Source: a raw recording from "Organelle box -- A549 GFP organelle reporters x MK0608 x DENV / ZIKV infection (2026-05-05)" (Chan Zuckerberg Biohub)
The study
Live A549 human lung adenocarcinoma cells, each well carrying one GFP organelle marker and one mCherry virus reporter, are imaged with no virus, dengue or Zika virus, and with DMSO (vehicle) or MK-0608, a blocker of viral genome replication.

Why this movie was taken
It is one field of well F2 (16 fields, which may overlap and are not independent replicates), the uninfected DMSO control; companion movies show uninfected cells with 30 µM MK-0608 and Zika-infected cells with DMSO. Top left: GFP-TOMM20 (mitochondrial outer membrane), a maximum projection that may miss part of the cells' depth. Top right: label-free phase, one plane. Bottom left: mCherry pAL17, a ZIKV translocation sensor; from general knowledge, not the record, such sensors are anchored in the endoplasmic reticulum and enter the nucleus once viral protease cuts them. Bottom right: merge, GFP green, mCherry magenta. Spinning-disk confocal, 0.353 µm per pixel, fixed contrast, gamma 0.7; the brightest parts can saturate. Four frames, at 0, 6, 12 and 18 h after the first; cells can move, divide or detach unseen between them. No correction for bleaching, drift or focus.

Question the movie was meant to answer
Without virus or antiviral, how do the mitochondrial network, the sensor's distribution and the cells' shape, number and position compare across 18 h?

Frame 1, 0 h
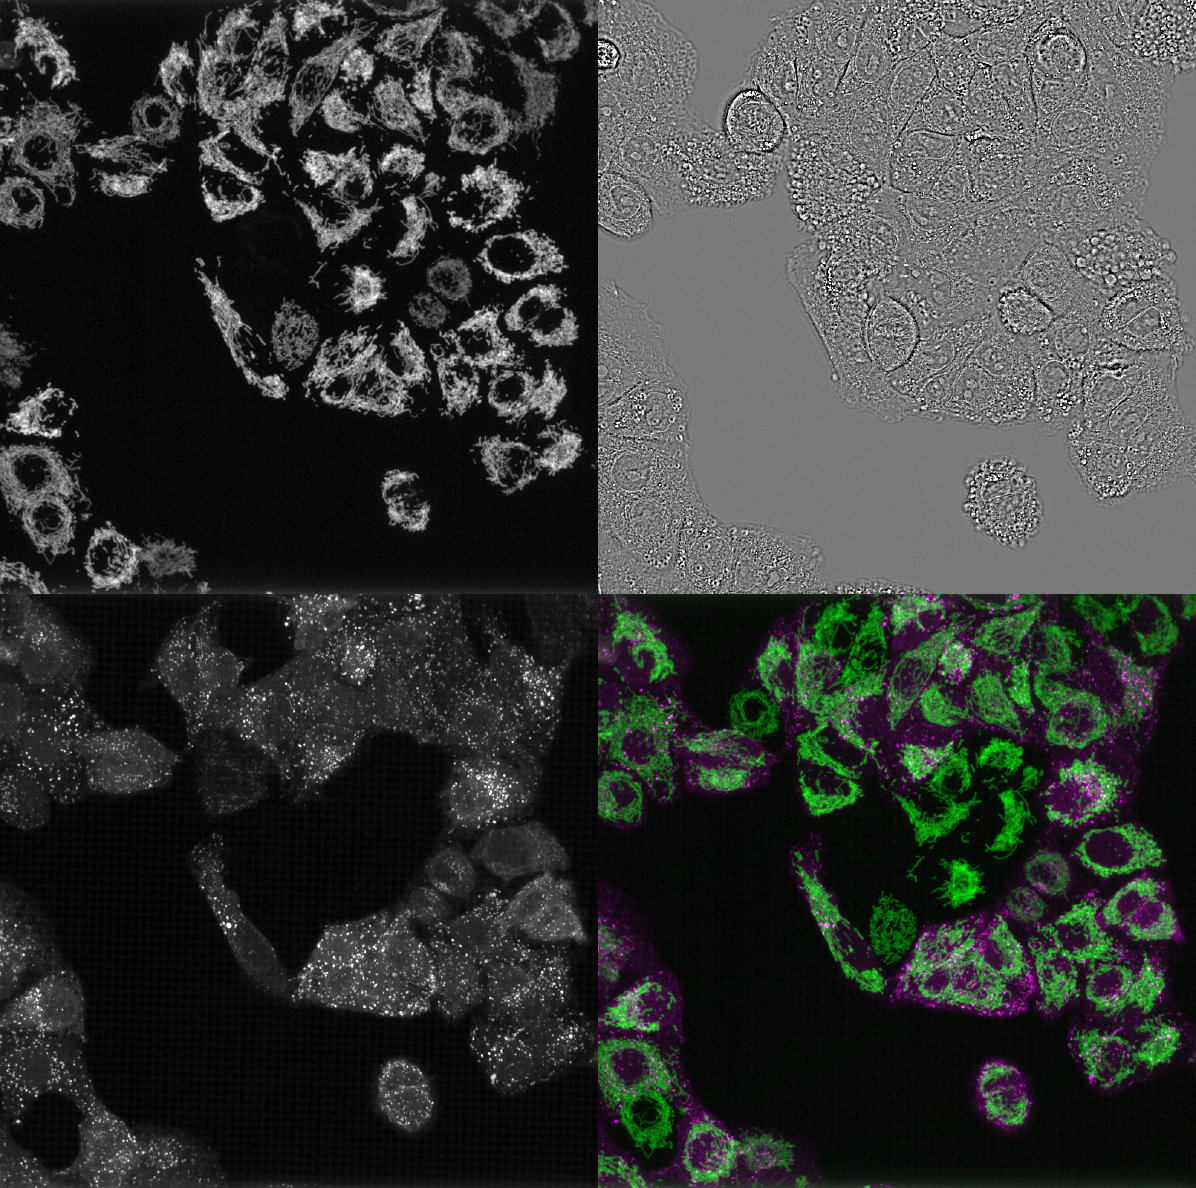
These A549 cells are an uninfected, vehicle-treated epithelial baseline, growing as cohesive islands with bare substrate, about 29% of the field, between them. TOMM20 sits in the mitochondrial outer membrane as part of the protein import machinery, so its GFP tag outlines a network that normally keeps fusing, dividing and moving along microtubules. The ZIKV sensor should stay tethered to the ER until viral protease cuts it. With no virus, the later frames test how much mitochondria, sensor and cell layer change on their own.

Most cells hold dense, thread-like mitochondria wrapped around unlabelled nuclei, a well-connected state that gives no sign of widespread fragmentation. One rounded cell inside the main island instead has short mitochondria dispersed throughout and no clear nuclear outline in phase, as in mitosis. Two small, round neighbours nearby may be recent daughters, although only one stands up rounded in phase; without a DNA marker, both are guesses.

The sensor is diffuse and punctate. Several nucleus-like ovals already hold diffuse signal, but usually less than the cytoplasm around them, so there is no nuclear enrichment, as expected without protease. The puncta are probably aggregates or lysosomal reporter. Several cells with bright TOMM20 have almost no sensor, and phase shows cells in an area nearly dark for both, so expression is mosaic and sensor-dark areas are not empty. One isolated, rounded body with a granular, knobbly edge is probably two cells pressed together: a boundary crosses it in phase and in the sensor, and its mitochondria form two masses. They may be recent daughters or a poorly spread pair.

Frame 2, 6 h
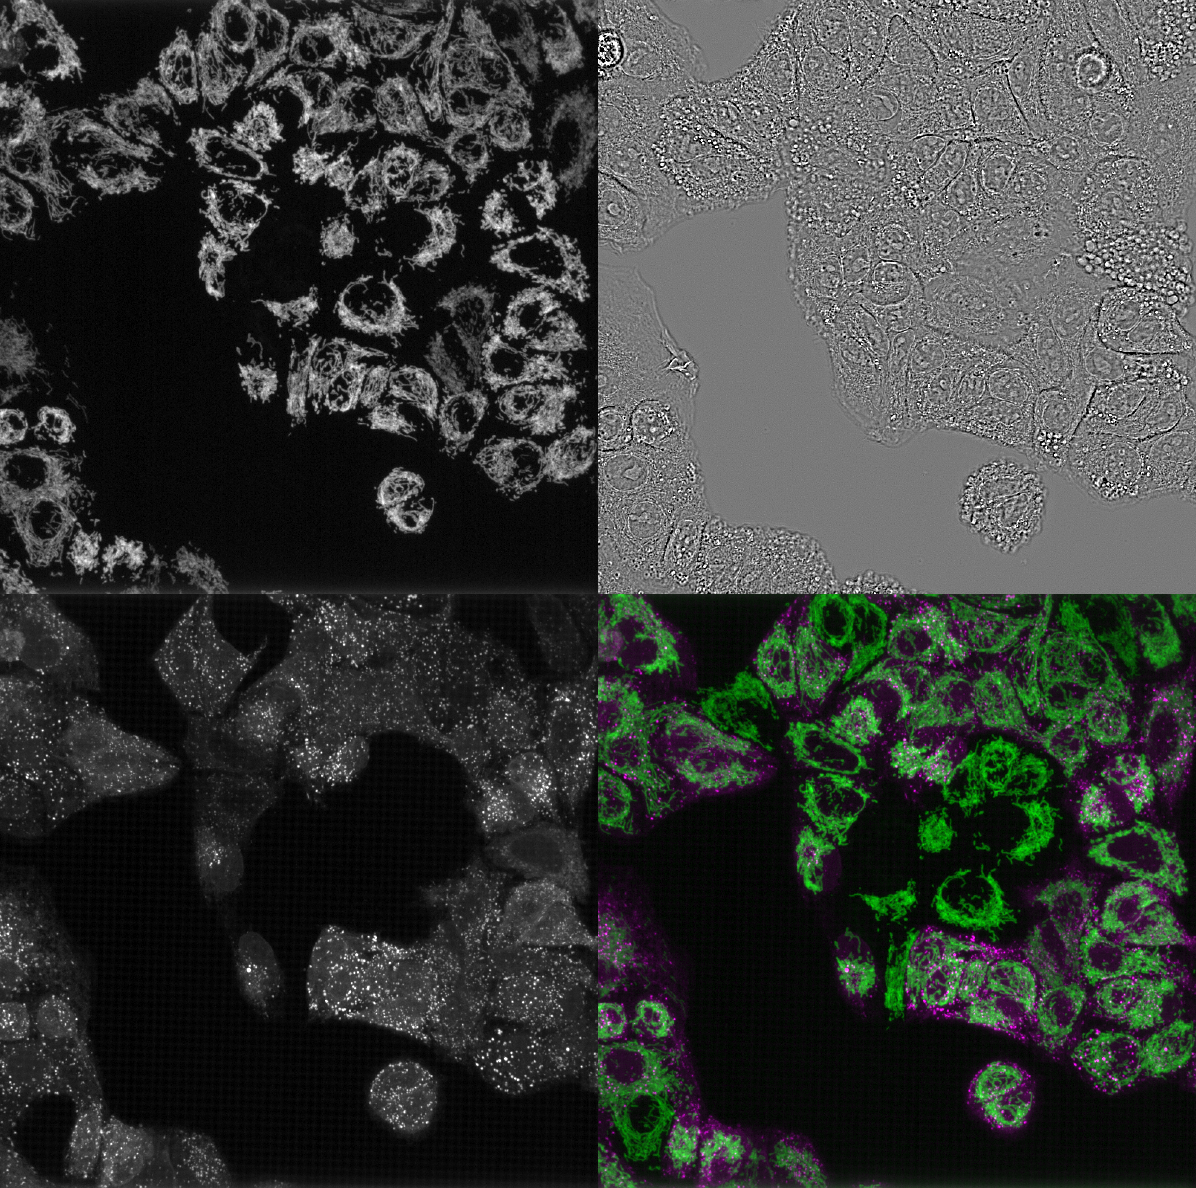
The uninfected layer keeps dividing, respreading and rearranging, and bare substrate falls from about 29% to 23% of the field, partly because cells close the gaps at the far side of the main island. The two small, faint-TOMM20 neighbours seem to have flattened into a pair with drawn-out networks, which supports, without proving, that they were recent daughters. The mitosis-like cell with dispersed mitochondria is gone from its place, and narrow or compact sensor-poor cells lie nearby, possibly its progeny. The long sensor-positive cell on the island's free edge is replaced by two smaller ones, perhaps by an unseen division. A rounded cell near the junction between islands has also probably spread. New compact pairs in the neighbouring island suggest more divisions.

Networks remain mostly thread-like, so their altered shapes probably follow cell shape rather than widespread fission. The sensor stays punctate and mosaic. Some mitochondria-free, nucleus-like ovals hold diffuse signal, as at the start and still mostly below the surrounding cytoplasm, suggesting a small protease-independent nuclear background or overlap from signal above and below.

The isolated pair has spread slightly and is now clearer as two cells: mitochondria form two separate rings, with a cell boundary between them. Both remain granular, attached and closely pressed. They may be daughters slow to respread or a poorly attached pair.

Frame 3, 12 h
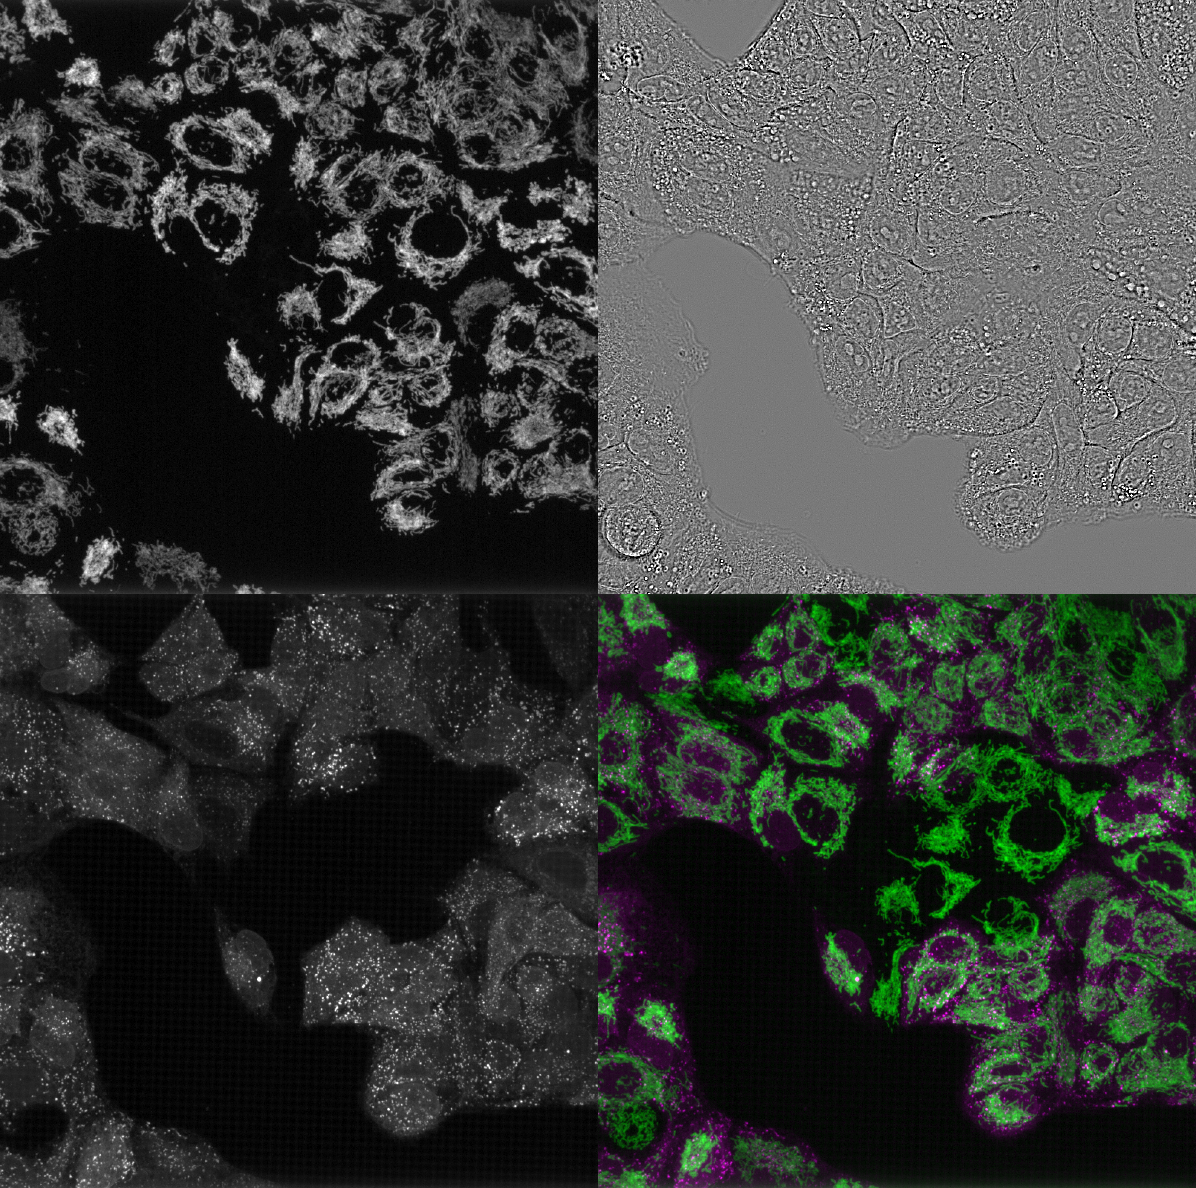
The uninfected layer is still growing and closing its gaps; bare substrate falls to about 19% of the field. In the left island, a sensor-dark cell that had a flat network around its nucleus is now rounded and thick-edged, with short mitochondria spread throughout, as expected if it is entering mitosis and its network has fragmented. Just above it, the compact pair seen at 6 h has flattened, consistent with daughters respreading. Cells also fill more of the corner where the islands meet, narrowing the bare space.

The formerly isolated pair has joined the main island, whose edge has reached it. Its two cells are probably the ones now stacked at that edge, each with a thread-like network around its own nucleus and a clear boundary between them. This weakens a reading of lasting stress: they were probably slow to spread but viable.

Networks elsewhere remain thread-like and perinuclear. The sensor remains punctate and mosaic. Diffuse signal still fills a few mitochondria-free, nucleus-like ovals at about four-fifths of the nearby cytoplasmic level, as before, so this probably represents background rather than progressive translocation. The brightest puncta have become sparser without a matching loss of diffuse signal.

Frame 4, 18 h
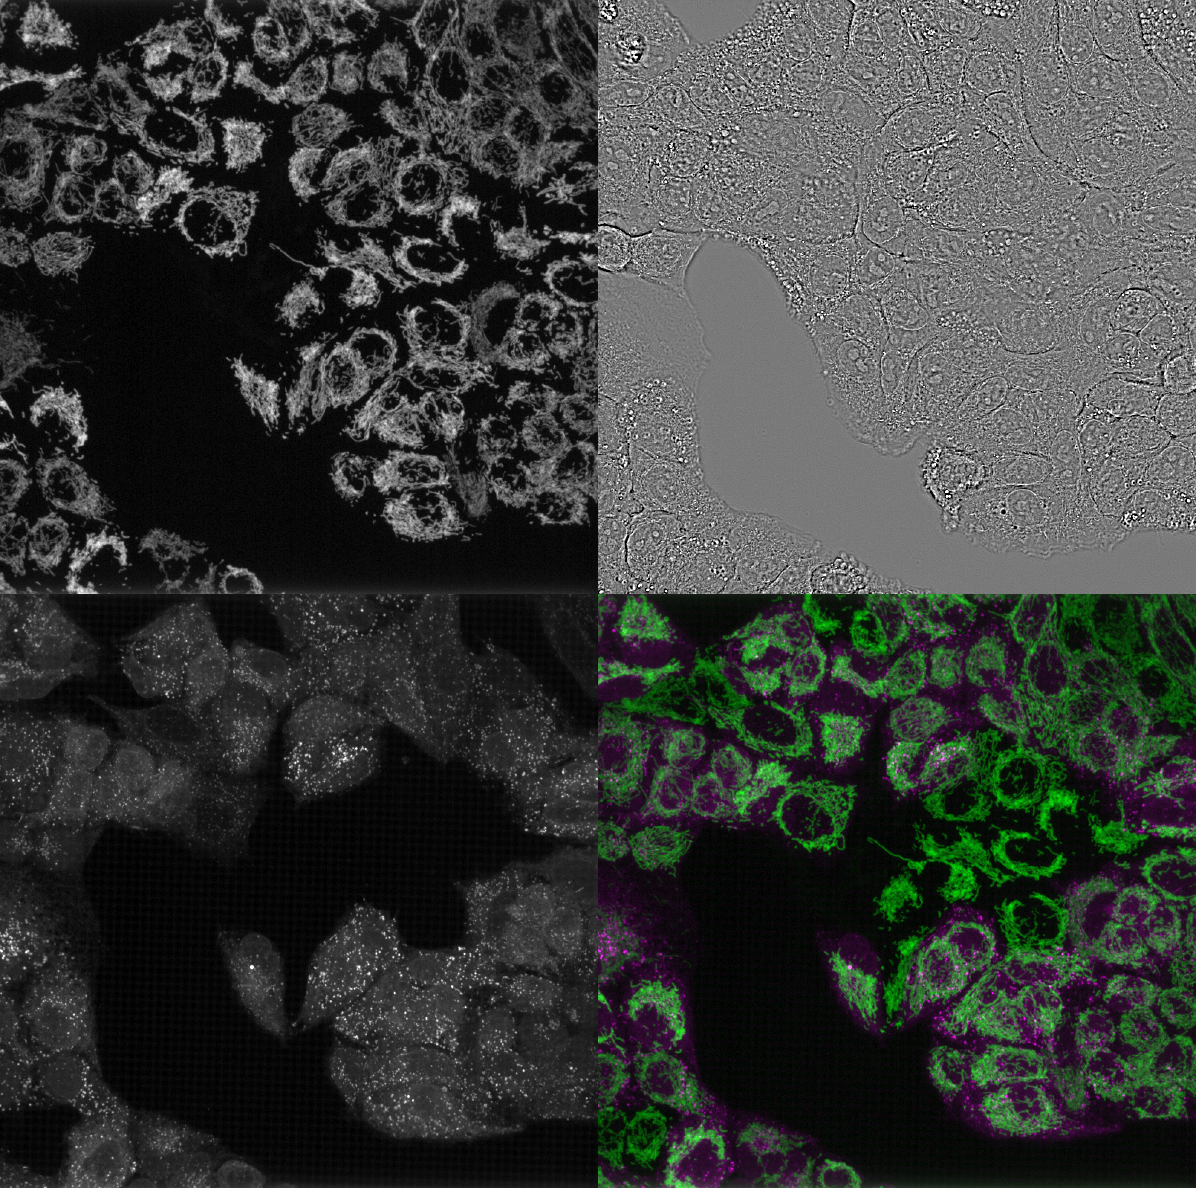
The uninfected layer goes on dividing and respreading. The mitosis-like cell of the left island is replaced by two adjacent sensor-dark cells with thread-like, perinuclear networks. This is good evidence that it divided and that its mitochondria, fragmented for mitosis, re-fused in the daughters, as known from other cells (PMC8595210). Where the islands meet, two adjoining sensor-positive cells have given way to about four smaller ones, probably by division.

Cells fill more of the corner between the islands, and bare substrate falls to about 15% of the field. The left island's broad lamella facing the gap moves only about 1 to 4 µm, so closure is uneven. The two cells of the formerly isolated pair have probably flattened, and the outer one has put out a thin lamella, supporting slow spreading. A granular, knobbly cell now beside them still has a mitochondrial network; its origin and health are unclear.

The sensor does not move further into nuclei: nucleus-like ovals still hold about three-quarters of the nearby cytoplasmic signal. Two of the small new cells look evenly filled because they are compact, with the bright area matching the whole cell body and its mitochondria. Puncta persist, but the brightest are about half as dense as at 0 h, by dilution, turnover or bleaching. Over 18 h, the baseline is therefore growth, mosaic expression and low nuclear background, with mitochondrial fragmentation seen mainly around division.

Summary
These uninfected A549 cells grow as attached islands, and each cell reshapes its mitochondrial network as it spreads, packs or divides. At 0 h most networks are thread-like and perinuclear, but a rounded cell has dispersed, short mitochondria, as in mitosis. By 6 h it is gone from its place, and two small, faint-TOMM20 neighbours have probably flattened with drawn-out networks. An isolated granular body, resolved by 6 h as two closely pressed cells, has joined the main island by 12 h, when a cell in the left island rounds up with dispersed mitochondria. By 18 h two adjacent cells with perinuclear threads replace that cell, the clearest evidence of a division, although the split itself went unseen.

The ZIKV sensor, which should stay tethered to the ER without viral protease, remains punctate and mosaic. Diffuse signal fills some nucleus-like ovals from 0 h, mostly below the cytoplasmic level, and does not build up. Mitochondria therefore change mainly with cell shape and division, without layer-wide fragmentation.

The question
The movie answers this partly. The 0 and 18 h frames show that most mitochondria stay thread-like, while the 12 and 18 h frames link the clearest dispersal to a probable division. In all four frames the sensor stays punctate and uneven without nuclear accumulation: the median nucleus-to-cytoplasm ratio, from 11 to 19 mitochondria-free ovals per frame, goes from 0.82 to 0.76. In one companion Zika-infected field, by contrast, many nuclei fill strongly with sensor by 12 and 18 h. Here cells flatten, pack more closely and fill gaps unevenly; bare substrate falls from 29 to 15% of the field, and cell number appears to rise.

Cell number is not measured, because cells can divide, enter or leave unseen. With no nuclear marker, nuclear signal is only inferred, and fine network changes are uncertain in projections. One field cannot establish effects of virus or MK-0608.

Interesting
1. A cohesive patch of TOMM20-positive cells inside the main island stays sensor-dark, at nearly the level of bare substrate, from 0 to 18 h. This could be a clone that lost or silenced the sensor, and would make translocation undetectable there. The patch is clear; its origin is a guess. Lineage tracking, sorting, and sensor DNA and RNA measurements would test it.

2. The brightest sensor puncta thin out from about 40 to 22 per 1000 µm² of cell area, while diffuse signal does not fall; one field each of two uninfected wells, one DMSO and one MK-0608, shows some of the same. If puncta are lysosomal or aggregated reporter, growth may dilute them and turnover clear them. Bleaching could also dim slowly renewed puncta while new synthesis restores the diffuse pool. The drop is measured; I have low confidence in its cause. A lysosome marker and less-exposed control fields would separate these.

3. Where the islands meet, about four small cells replace two larger nucleus-bearing ones between 12 and 18 h. A boundary between the two nuclei at 6 and 12 h favours two neighbours, possibly sisters, that divided almost together; a binucleate cell or nuclei made by abnormal mitosis is less likely. My confidence is moderate. DNA and membrane labels with 10-minute imaging would decide.

